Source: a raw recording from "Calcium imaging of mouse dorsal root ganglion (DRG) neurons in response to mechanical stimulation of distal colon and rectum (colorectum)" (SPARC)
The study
The authors image mouse dorsal root ganglia (DRG) ex vivo, still connected to the distal colon and rectum, to characterise how colorectal sensory neurons respond to mechanical and chemical stimuli and where they lie. VGLUT2 sensory neurons express GCaMP6f (brighter when calcium rises).

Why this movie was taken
It is one of many recordings, collected across ganglia, mice and stimuli. This is the T13 DRG of a male mouse, 20.1 weeks, saline group. The stimulus, read from the file name, is probably graded colorectal distension (steps from 15 to 60 mmHg); onset times are not recorded. Only a small share of a ganglion's neurons serve the colon. Widefield, 180 frames, given as 0 to 26.9 s, but the record's frame rate and pixel size do not fit this file; scale unknown. One frame in 15 of 2700 was kept, so brief events can be missed. Top: fluorescence, reduced in size. Bottom: same field, aligned, each spot's rise over baseline relative to its surroundings (black none, white 4%), lightly smoothed. It hides field-wide changes; focus shifts, movement or debris can light it up, and rings or crescents when tissue shifts are probably dust. The recording was not chosen for its content and may be uneventful.

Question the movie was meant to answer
Do any neurons in this ganglion change their calcium signal during the recording, and if so which, when and for how long?

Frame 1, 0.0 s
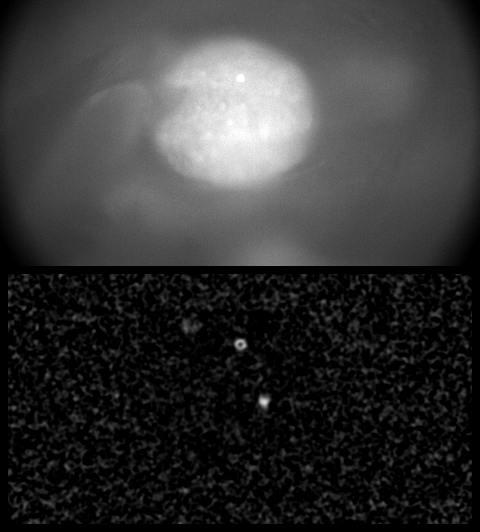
The rounded ganglion is a T13 DRG, packed with the cell bodies of sensory neurons, each sending one axon branch to the periphery and another toward the spinal cord. In colorectal afferents, stretch of the gut wall opens mechanically gated channels in the endings, and spikes travel along the axon. When they invade the soma, voltage-gated calcium channels open, calcium binds GCaMP6f and the cell brightens; pumps and buffers then clear the calcium over seconds. Distension, if that is the stimulus, should therefore pick out a few scattered somata, since most neurons here serve other targets.

At the start, most of the ganglion shows no local rise, although resting GCaMP6f, summed with out-of-focus cells, makes it glow throughout. One compact, soma-like spot near the middle of the ganglion is already above its baseline, so this neuron probably has raised calcium, either from spontaneous firing or from activity before recording began; its later decay or persistence will test that. The brightest soma, nearer the upper edge, may also be heavily loaded with calcium. Its centre is saturated and cannot register a further rise, so only its rim stands above baseline, as a ring. A bright particle would saturate too, so only a change over time can decide. A faint patch at the upper-left margin is too weak to assign to a cell.

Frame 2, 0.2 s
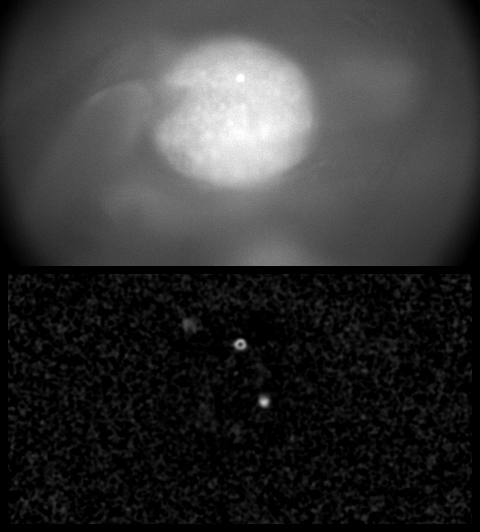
The mid-ganglion neuron still holds raised calcium, and no other neuron has clearly joined it. Its signal fills the soma in both frames, and the slight difference in brightness is within the flicker between neighbouring frames, so neither a new burst of calcium entry nor clearance can be read yet. Persistence is expected either way: GCaMP6f and the soma's calcium pumps usually take longer than this labelled interval to return to rest, and continued firing would also hold the signal up.

The brightest soma is unchanged, its centre still saturated and its rim above baseline. That fits a neuron whose calcium is high and steady, but saturation would hide any moderate swing. The faint patch at the upper-left margin recurs in the same place, so it is probably not random noise; at the ganglion's edge it could be a dim or deep neuron or a tissue shift. Nothing here marks a stimulus onset.

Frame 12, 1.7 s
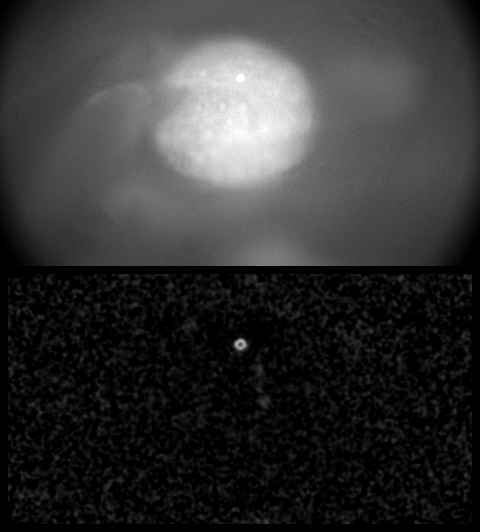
The mid-ganglion neuron is clearing its calcium: its signal falls quickly at first and then more slowly, until only a faint trace remains at 1.7 s. A decline that flattens toward baseline is what to expect when spiking has stopped or slowed, so that pumps and mitochondria remove calcium and GCaMP6f releases what it had bound. The fall fits a time constant of a little over 1 s of labelled time, though the uncertain frame rate limits trust in that value. This supports a calcium transient already under way when recording began, and argues against firing sustained at its earlier level. Its trigger is out of view.

The brightest soma keeps its saturated centre and raised rim while this neuron fades, so it does not follow that transient; whether its own calcium is steady cannot be seen through the saturation. The upper-left patch is weakening, and a dim smudge just above the decaying neuron is too weak to call a cell. No new neuron has clearly responded.

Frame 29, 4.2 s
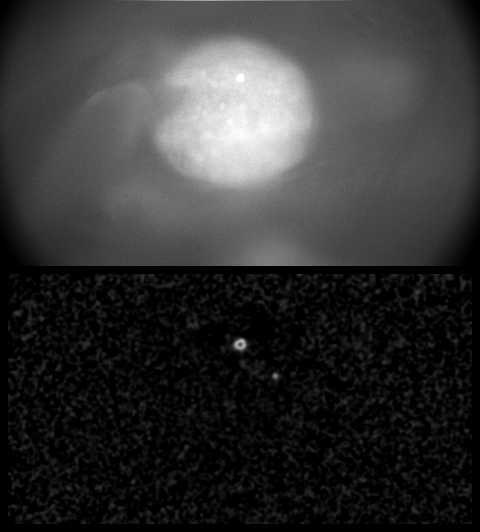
A second neuron is beginning to load calcium. It lies between the mid-ganglion neuron and the right edge of the ganglion. Its soma hints at a rise from about 2.7 s, shows faintly at 3.8 s and is clearly brighter at 4.2 s. The signal is small, compact and filled, and it strengthens in one fixed place without a partnering dark edge, which fits calcium entry during spiking better than tissue shift. A build-up over successive frames suggests repeated spikes adding calcium faster than it is cleared, though the sparse sampling cannot separate spikes. Whether gut distension or spontaneous firing drives it cannot be told.

The mid-ganglion neuron's remaining trace shrinks toward baseline over the same period and does not rise with the new cell, so the two are not firing together. The brightest soma stays saturated at its centre with a raised rim, so it still reads as either a strongly loaded neuron or a constant bright object.

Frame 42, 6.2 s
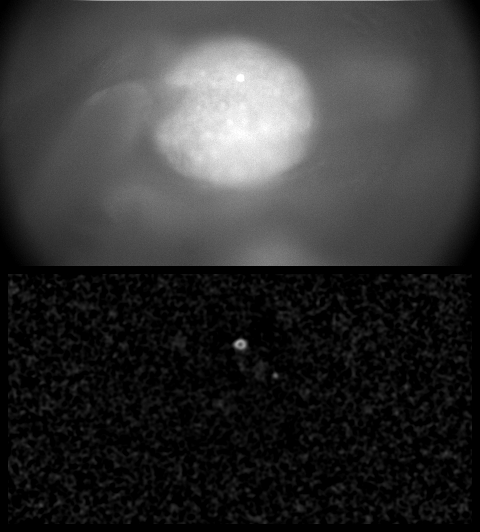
The second neuron has made a real calcium transient and is now past its peak. Its soma stays a filled spot in one place, at its strongest from about 4.2 to 5.3 s, then dims through 5.6 s and is still above baseline at 6.2 s. Calcium entry outpaced clearance for a second or so of labelled time, then spiking probably slowed or stopped, leaving pumps and buffers to win. Weak continued firing could also sustain the remaining signal.

A small neuron just inside the ganglion's right edge may have fired a very brief burst. Its compact spot jumps up at 5.0 s, stays bright for about three further frames and fades by 5.6 to 5.7 s. A steep rise and quick fall in one place is what a few spikes would give, but at this strength one event is only suggestive.

Between the second neuron and the brightest soma, a broad, dim patch becomes more evident by 5.9 to 6.2 s. It could be a deeper, out-of-focus neuron, but tissue movement would look similar at this strength. The mid-ganglion neuron stays quiet, and the brightest soma stays saturated, so a change in it could be missed.

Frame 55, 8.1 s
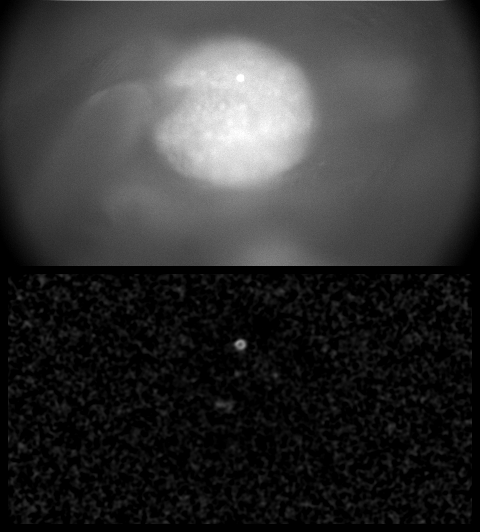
The second neuron is finishing its calcium transient, but not in one smooth fall. Its soma dims by 6.5 to 6.9 s, rises again to nearly its first peak at 7.2 s, then fades through 7.5 and 7.8 s to a faint trace at 8.1 s. The rise builds over two frames and then decays, well above the flicker, so a few more spikes probably topped up its calcium. Clearance now prevails, and the cell has stayed above baseline for over 4 s of labelled time. The broad patch beside it also fades by 8.1 s, so it may have been a dim, deeper neuron, but it never resolved into a soma.

In the lower-central ganglion, a faint area strengthens from about 6 s, gathers into a small filled spot at 7.7 s and persists to 8.1 s with a weaker lobe beside it. The climb continued while the tissue held still, so one or two dim neurons loading calcium is the better reading, though not yet secure. A weak spot below the brightest soma at 8.1 s is too new to count. The brightest soma is still saturated, but slightly less of it is at the limit by 8.1 s, which could be the first sign of a fall.

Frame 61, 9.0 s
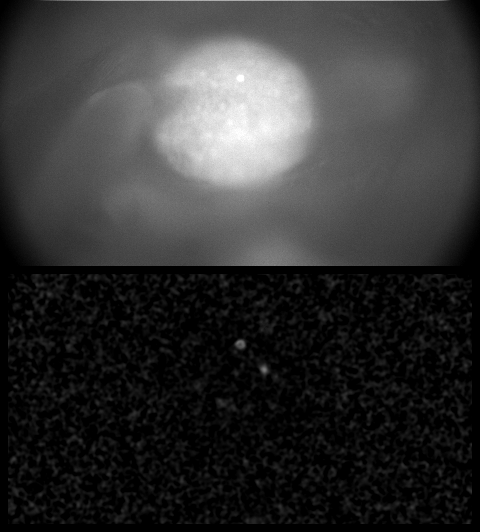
A third neuron has started a calcium transient. It sits just beside the second neuron, on the side facing the brightest soma, where the earlier broad patch lay. Its soma is barely visible at 8.6 s, clear at 8.7 s, strongest around 8.9 s and still bright at 9.0 s. The second neuron's faint trace remains separately visible, so this is a new cell rather than the old one displaced. The filled spot and steep rise fit a short burst of spikes opening somatic calcium channels, a faster build-up than the second neuron showed. Neighbours firing in turn need not share a target or stimulus.

The brightest soma is losing signal: its saturated area shrinks and its rim drops steeply between 8.1 and 9.0 s while surrounding cells keep their brightness and sharpness. That is what a heavily loaded neuron would do as spiking slows and clearance takes over, and a focus drift should have softened its neighbours too. The centre looks dark only because it is still saturated. The lower-central area weakens, and the weak spot below the brightest soma has not lasted.

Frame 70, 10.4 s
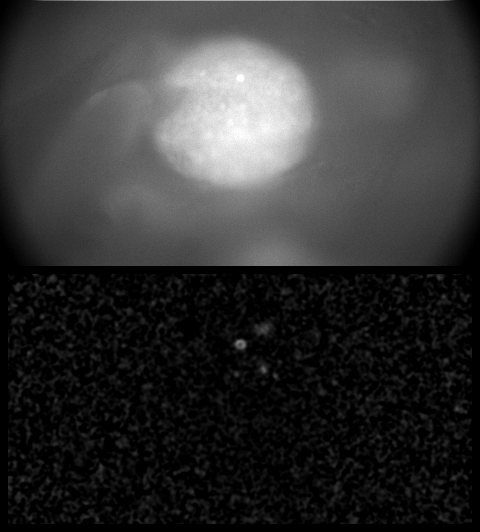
The third neuron has fired again and is now clearing its calcium, which confirms it as a real responder. Its soma dims at 9.3 s, jumps to a stronger peak at 9.6 s, stays bright at 9.9 s, then falls by 10.4 s without quite reaching baseline. The dip followed by a higher peak fits a second burst of spikes adding calcium before the first load was cleared, rather than one smooth transient. The second neuron's weak, separate spot is again visible beside it, but is too faint to call renewed firing.

Toward the ganglion's upper edge, beyond the brightest soma, a fourth neuron is probably loading calcium. A broad patch there strengthens from about 9.3 s to 10.4 s while focus and position hold steady; its soft outline suggests a deeper cell seen through overlying tissue.

The brightest soma stops fading and steps back up at 9.6 s, holding through 10.4 s, in the same frame as the third neuron's second burst. A partial refill by renewed spiking explains this best, and makes a particle less likely. The lower-central area has faded. A weak spot below the brightest soma has returned, still too dim to count.

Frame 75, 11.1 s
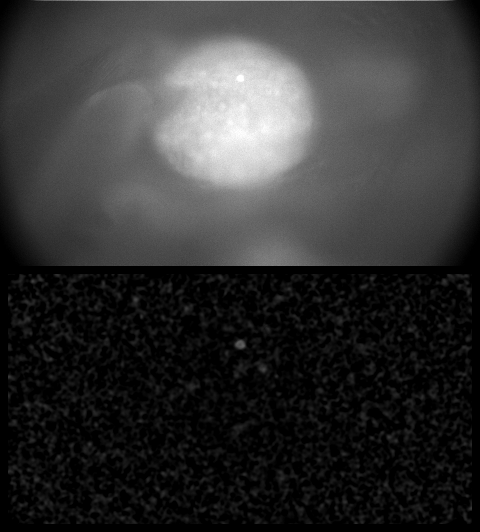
The third neuron has cleared most of its second calcium load, and a small third refill may be starting. Its soma dims to a faint trace by 10.7 to 10.8 s, then strengthens slightly in the same place at 11.0 and 11.1 s. A few more spikes would do this, but the rise is small and broader than the earlier compact spot. The second neuron's spot sinks to a trace, giving no sign of renewed firing.

The weak spot below the brightest soma persists at 10.5 and 10.7 s before fading by 11.1 s. Its compact shape over successive frames makes a small, brief neuronal transient possible, though not secure.

The fourth neuron's patch toward the upper edge sinks to near the noise by 10.8 to 11.1 s, as clearance after a modest load would do; it still has not resolved into a sharp soma. The brightest soma is fading again after its refill. The saturated area at its centre shrinks, so the ring closes into a dim, filled disc, which is calcium falling in a cell no longer fully saturated rather than a change of focus.

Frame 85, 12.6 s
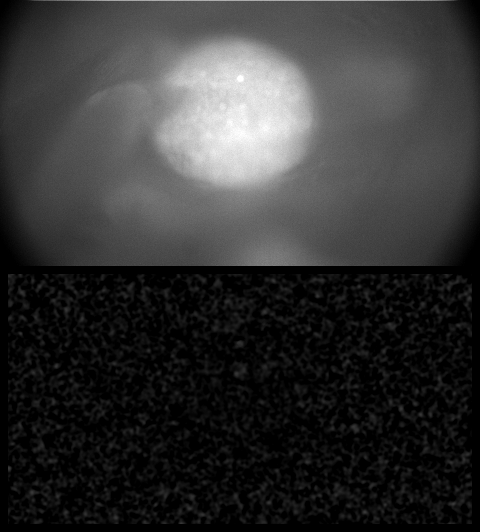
The third neuron has returned close to baseline: its faint trace at 11.1 s drops toward the noise by 11.6 s and stays there. The possible third refill therefore did not develop, and clearance has outlasted any spiking strong enough to detect. The second neuron shows at most a weak trace.

The brightest soma keeps clearing calcium. Its signal falls steadily to a faint remnant by 12.6 s, and in raw fluorescence its saturated core shrinks by about a quarter, though it remains the brightest object in the ganglion. Other somata do not dim with it, which argues against focus, and bleaching would not have allowed the earlier partial refill.

The spot just below the brightest soma now recurs from 11.4 to 12.3 s, then is broader and dimmer at 12.6 s. That persistence strengthens the case for a weakly active neuron there, perhaps firing a few spikes, but its outline changes between frames, so neighbouring cells could contribute. The fourth neuron's patch toward the upper edge returns briefly at 11.4 to 11.6 s and fades by 11.9 s, probably another small load in the same deep cell.

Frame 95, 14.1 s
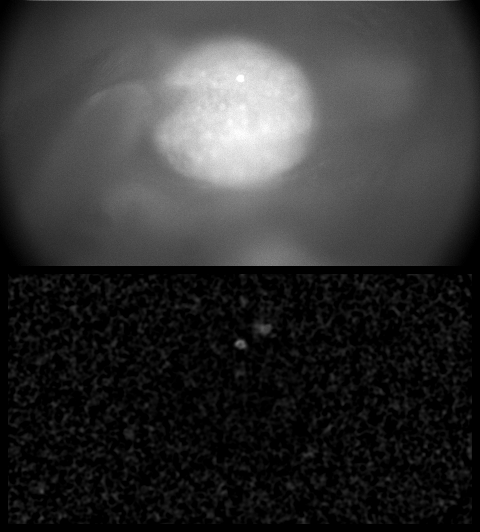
Two neurons take up calcium together near 14.0 s. The fourth neuron, toward the ganglion's upper edge, first makes a separate brief load: a faint rise at 13.1 s strengthens at 13.4 s and sinks by 13.7 to 13.8 s. It then returns at 14.0 to 14.1 s with a compact lobe inside a broader haze. This is the place of the earlier fluctuating patch, so repeated spiking in one somewhat deep cell, its light scattered by overlying tissue, fits best.

In the same frame, at 14.0 s, the brightest soma jumps back up after several seconds of decline. Its saturated core nearly doubles in area within one frame, and its ring reappears because the centre is again at the limit. The ganglion's other cells neither brighten, shift nor lose sharpness, so a burst of spikes refilling this neuron explains the jump and a focus change does not. The brightest soma is therefore a real responder. Shared drive or chance could put the two rises in one frame.

The spot below the brightest soma recurs weakly, still unproven, and the second and third neurons stay close to baseline.

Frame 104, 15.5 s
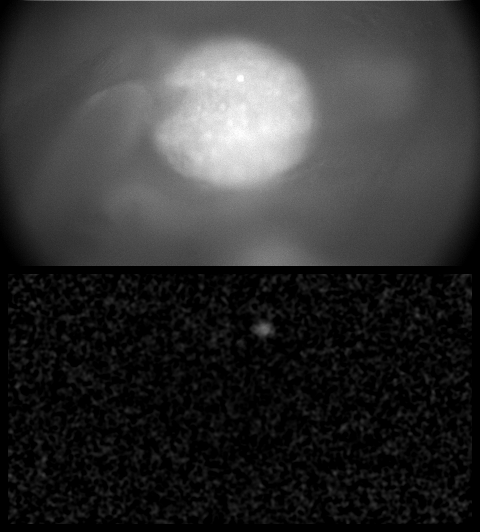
The fourth neuron is holding its calcium high, which makes it a real responder. Its signal, toward the ganglion's upper edge, persists in every frame from 14.1 to 15.5 s and gathers into a filled, rounded core with a soft halo. After its earlier short-lived rises, a plateau this long suggests continued spiking, with calcium entry roughly matching clearance, although slow removal from a single burst could contribute. The halo probably comes from light scattered above a deeper soma, but a co-active neighbour is possible.

The brightest soma, which rose in the same frame, takes a different course: it fades to a trace by 15.0 s and is nearly back to its pre-burst level by 15.5 s. A fast rise followed by a fall over about a second and a half is the shape of one burst and its clearance. Because the two cells part company so soon, no common optical change can explain both.

The spot below the brightest soma is compact at 14.4 to 14.6 s, then weakens by 15.2 s and disappears, so it stays unproven. The second and third neurons stay quiet.

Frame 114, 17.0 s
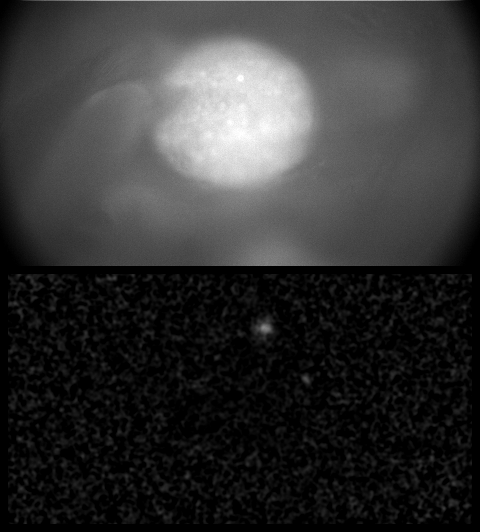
The fourth neuron is still holding its calcium high, now for about 3 s of labelled time since 14.1 s. Its filled core stays in one place in every frame, dips slightly around 16.2 s and ends at its strongest and most compact at 17.0 s. A single calcium load should have been visibly declining by now, as the mid-ganglion neuron's did, so continued spiking that keeps replacing cleared calcium is the better explanation. The last increase is small, and the whole ganglion flickers brighter at 17.0 s, so it is not a secure new burst. Sustained firing could fit a slowly adapting afferent under maintained stretch, but without stimulus timing that is a guess.

The neuron just inside the ganglion's right edge fires again. Its compact spot steps up at 16.8 s and is still bright at 17.0 s, in the place that flashed near 5 s. A repeat with the same abrupt onset makes a sparsely firing neuron more likely than debris or noise.

The brightest soma drops below its baseline, so it leaves the map of rises while still bright in raw fluorescence; its calcium is still falling. The first three neurons stay quiet.

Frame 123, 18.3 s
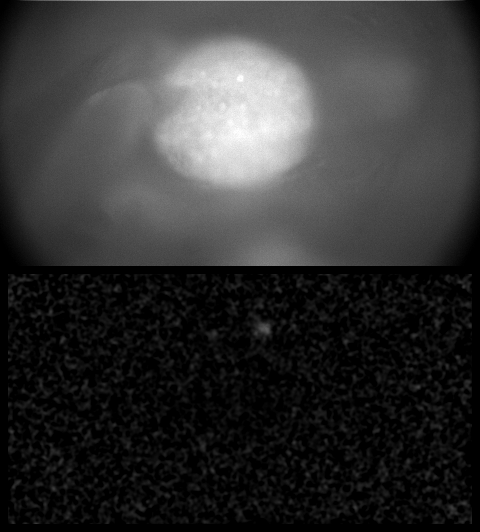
The fourth neuron is now losing calcium slowly, so its plateau is giving way. Its soma is strongest at 17.0 to 17.1 s, dips at 17.4 s, holds at a slightly lower level through 17.9 s, and is dimmer and less compact at 18.3 s, though still clearly above baseline. The mid-ganglion neuron lost most of its signal over a similar labelled time, so here spiking has probably slowed rather than stopped, with clearance only just exceeding entry. Slower calcium removal after a heavier load could look the same.

The right-edge neuron clears its second load: its spot dims at 17.1 s and lingers weakly until about 17.9 to 18.0 s before it is lost. A sharp rise with a slower tail is the course expected of a short burst, so with the earlier event it counts as a brief, repeating responder.

The brightest soma continues its slow fall in raw fluorescence, with little of its core still saturated by 18.3 s, so it has gone several seconds without a detectable refill. A faint smudge on the far side of it from the fourth neuron at 18.3 s is too weak to assign to a cell. The first three neurons stay quiet.

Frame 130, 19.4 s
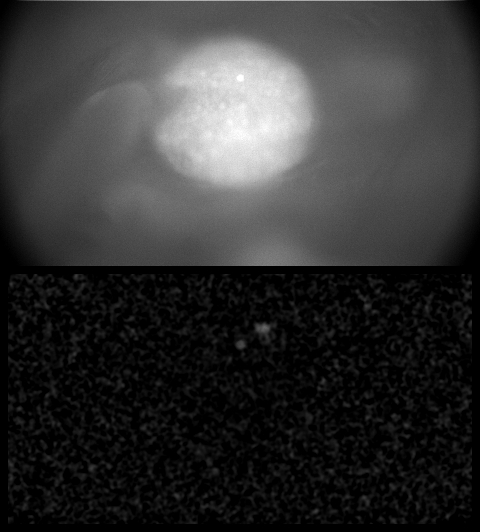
The brightest soma fires again. It has faded until little of it is saturated, then brightens abruptly at 18.5 to 18.6 s: its saturated core expands about fourfold within two frames, and from 18.8 s it dims steadily through 19.4 s. A rise this fast with a slower fall is a burst of spikes followed by calcium clearance. Its filled look, unlike the earlier ring, reflects less saturation at the centre. The ganglion's cells are at most marginally sharper at 18.5 s and none of the other resting somata brightens with it, so focus cannot account for the jump. This is the same abrupt refill it showed near 14.0 s, this time without the fourth neuron.

The fourth neuron has not simply run down. Its soma dims to a low near 18.9 s, then strengthens again by 19.2 to 19.4 s, as a few more spikes topping up its calcium would do. Its broader, two-lobed outline and a faint loop beneath it leave room for a co-active neighbour. The first three neurons and the right-edge neuron stay quiet.

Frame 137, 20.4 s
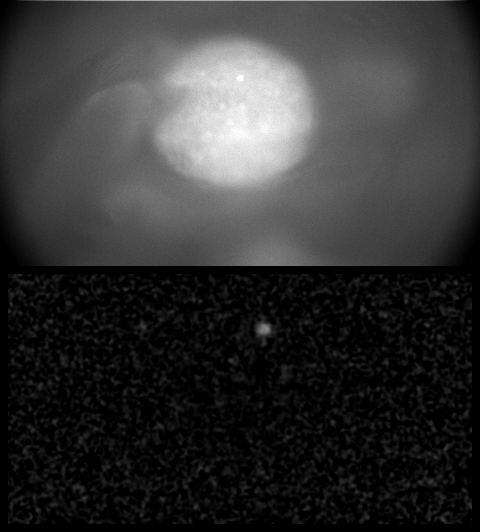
The fourth neuron is reloading calcium, so the recovery that began near 19.2 s was more than flicker. Its soma strengthens in nearly every frame and, by 20.3 to 20.4 s, its two-lobed outline has drawn into a compact, filled core. Renewed spiking, with calcium entry again outpacing clearance, explains the rise. The second lobe therefore never separated as a co-active neighbour. The cell has now stayed above baseline for about 6 s of labelled time, waxing and waning, which fits firing at a varying rate better than one slow transient.

The brightest soma clears the load from its latest burst: it fades from 19.5 s and its rise is lost by about 20.1 to 20.4 s, while its raw fluorescence keeps falling. The ganglion's cells look very slightly softer by 20.4 s, but their brightness holds, so clearance rather than focus is the main cause. The two cells again move in opposite directions, as independently firing neurons would.

A faint, diffuse patch appears from 20.1 s near the second and third neurons, too weak to call renewed firing.

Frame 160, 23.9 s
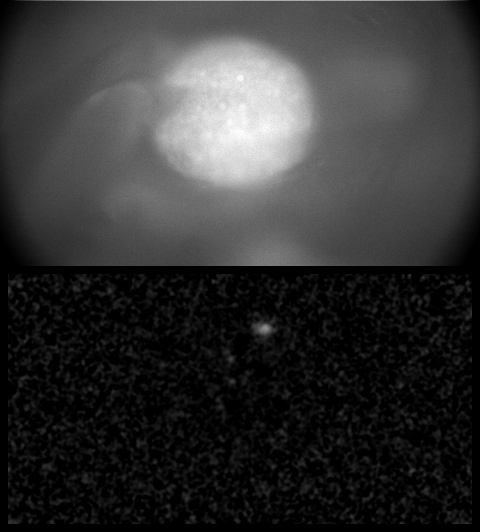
The fourth neuron is keeping its calcium high, so the reload seen at 20.4 s has become a second plateau. Its filled soma stays in place, is slightly softer at 21.0 to 22.2 s, reaches its brightest near 23.0 to 23.3 s and dims only a little by 23.9 s. These swings are small, so they do not prove separate bursts. With nearly 10 s of labelled time above baseline since 14.1 s, ongoing spiking that replaces cleared calcium remains the best explanation.

The right-edge neuron fires a third time: its spot rises at 20.6 to 20.7 s, peaks at 20.9 s and decays by about 21.8 s, in the same place as its two earlier events.

In the lower-central ganglion, the spot that was brightest at 7.7 s returns slowly from about 20 s, peaks near 22.7 s and weakens by 23.9 s. A dim neuron firing in two slow bouts is likely, though slight tissue drift could contribute. Two faint spots, below the brightest soma and near mid-ganglion, are new at 23.9 s and not yet responses. The brightest soma makes no new refill: it fades until nothing in it is saturated, with a slightly paler rim than centre, as cytosolic GCaMP6f around a nucleus would look. The second and third neurons stay quiet.

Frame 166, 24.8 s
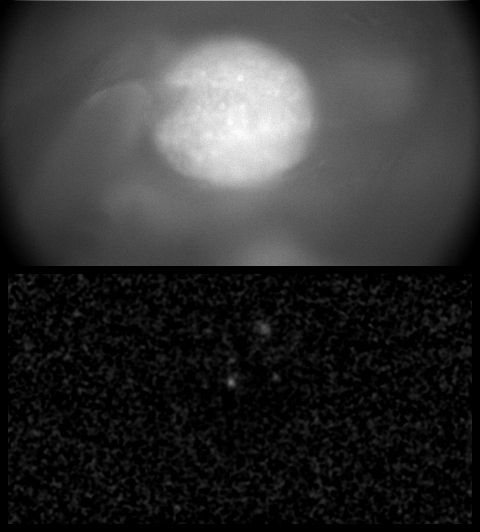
The fourth neuron is now clearing its calcium: its soma keeps its place but dims from about 24.2 s to a weak, still visible remnant at 24.8 s. Its second plateau is ending, probably because spiking has slowed or stopped and removal now exceeds entry. This fall is faster than the first plateau's slow sag.

Another neuron is loading calcium on the opposite side of the mid-ganglion from the first, three to four soma widths away, so it is a different cell. After a small bump near 24.0 s it almost vanishes at 24.3 s, then jumps at 24.5 s and stands as a compact, filled soma by 24.8 s. Faint streaks run above it, but the ganglion's sharpness and position are steady through the jump, so neither this rise nor the fourth neuron's fall needs an optical explanation.

The second neuron may be stirring: a small spot at its position shows at 24.2 s, weakens, then returns by 24.6 to 24.8 s. It is still too faint to call firing. The brightest soma continues to dim in raw fluorescence without a refill.

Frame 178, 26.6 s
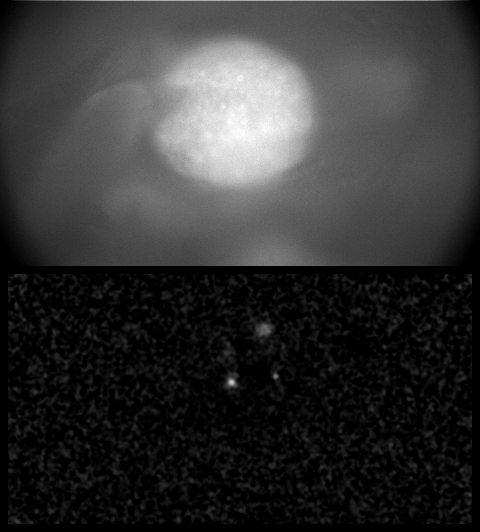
The newly active mid-ganglion neuron is firing for real, with calcium entry outpacing clearance in steps. Its filled soma stays in one place in every frame, sags slightly around 25.4 to 25.7 s, then climbs from 25.8 s to its strongest at 26.6 s. A plateau followed by further steps suggests separate bursts of spikes added before the earlier load was cleared. The ganglion's sharpness is steady, so focus does not explain the rise.

The fourth neuron was not finished, as the fall at 24.8 s suggested: it dims further to a low near 25.4 s, then partly reloads by 26.3 to 26.6 s, probably through renewed spiking. Its soma is broad, so scattered light may contribute.

The spot at the second neuron's position is lost from 25.1 s, then returns faintly at 26.3 s and compactly at 26.6 s, so that cell is probably reloading after a long quiet spell. These near-simultaneous rises could reflect shared drive, but coincidence remains possible. The brightest soma does not join them; it is still losing raw fluorescence and now only slightly exceeds its surroundings.

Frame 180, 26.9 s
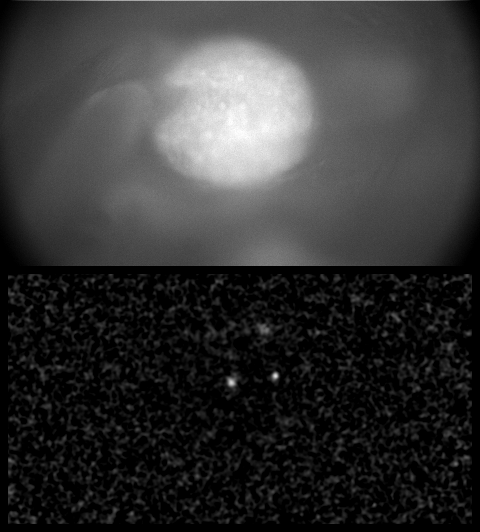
The second neuron is loading calcium again, which firms up the earlier tentative reading. The filled spot lies exactly where that cell fired near 5 s and brightens from 26.6 through 26.7 to 26.9 s, passing its earlier peak. Spikes are probably adding calcium faster than it is cleared, and the rise is still under way as recording stops.

The late mid-ganglion neuron holds its calcium roughly steady at its highest level. The fourth neuron looks more broken at 26.9 s because that frame is noisier, but its raw fluorescence is about level. One cell climbing while two hold argues against a common optical change, and gives no support for tightly synchronised drive.

The recording ends with the late and second neurons clearly active and the fourth at a moderate level, while the brightest soma has dimmed until it barely stands out. Across it, a few scattered neurons fired at different times, from the right-edge neuron's brief flashes to the fourth's long plateaus and the brightest soma's slow decline broken by refills. Without stimulus times, distension and spontaneous firing remain inseparable.

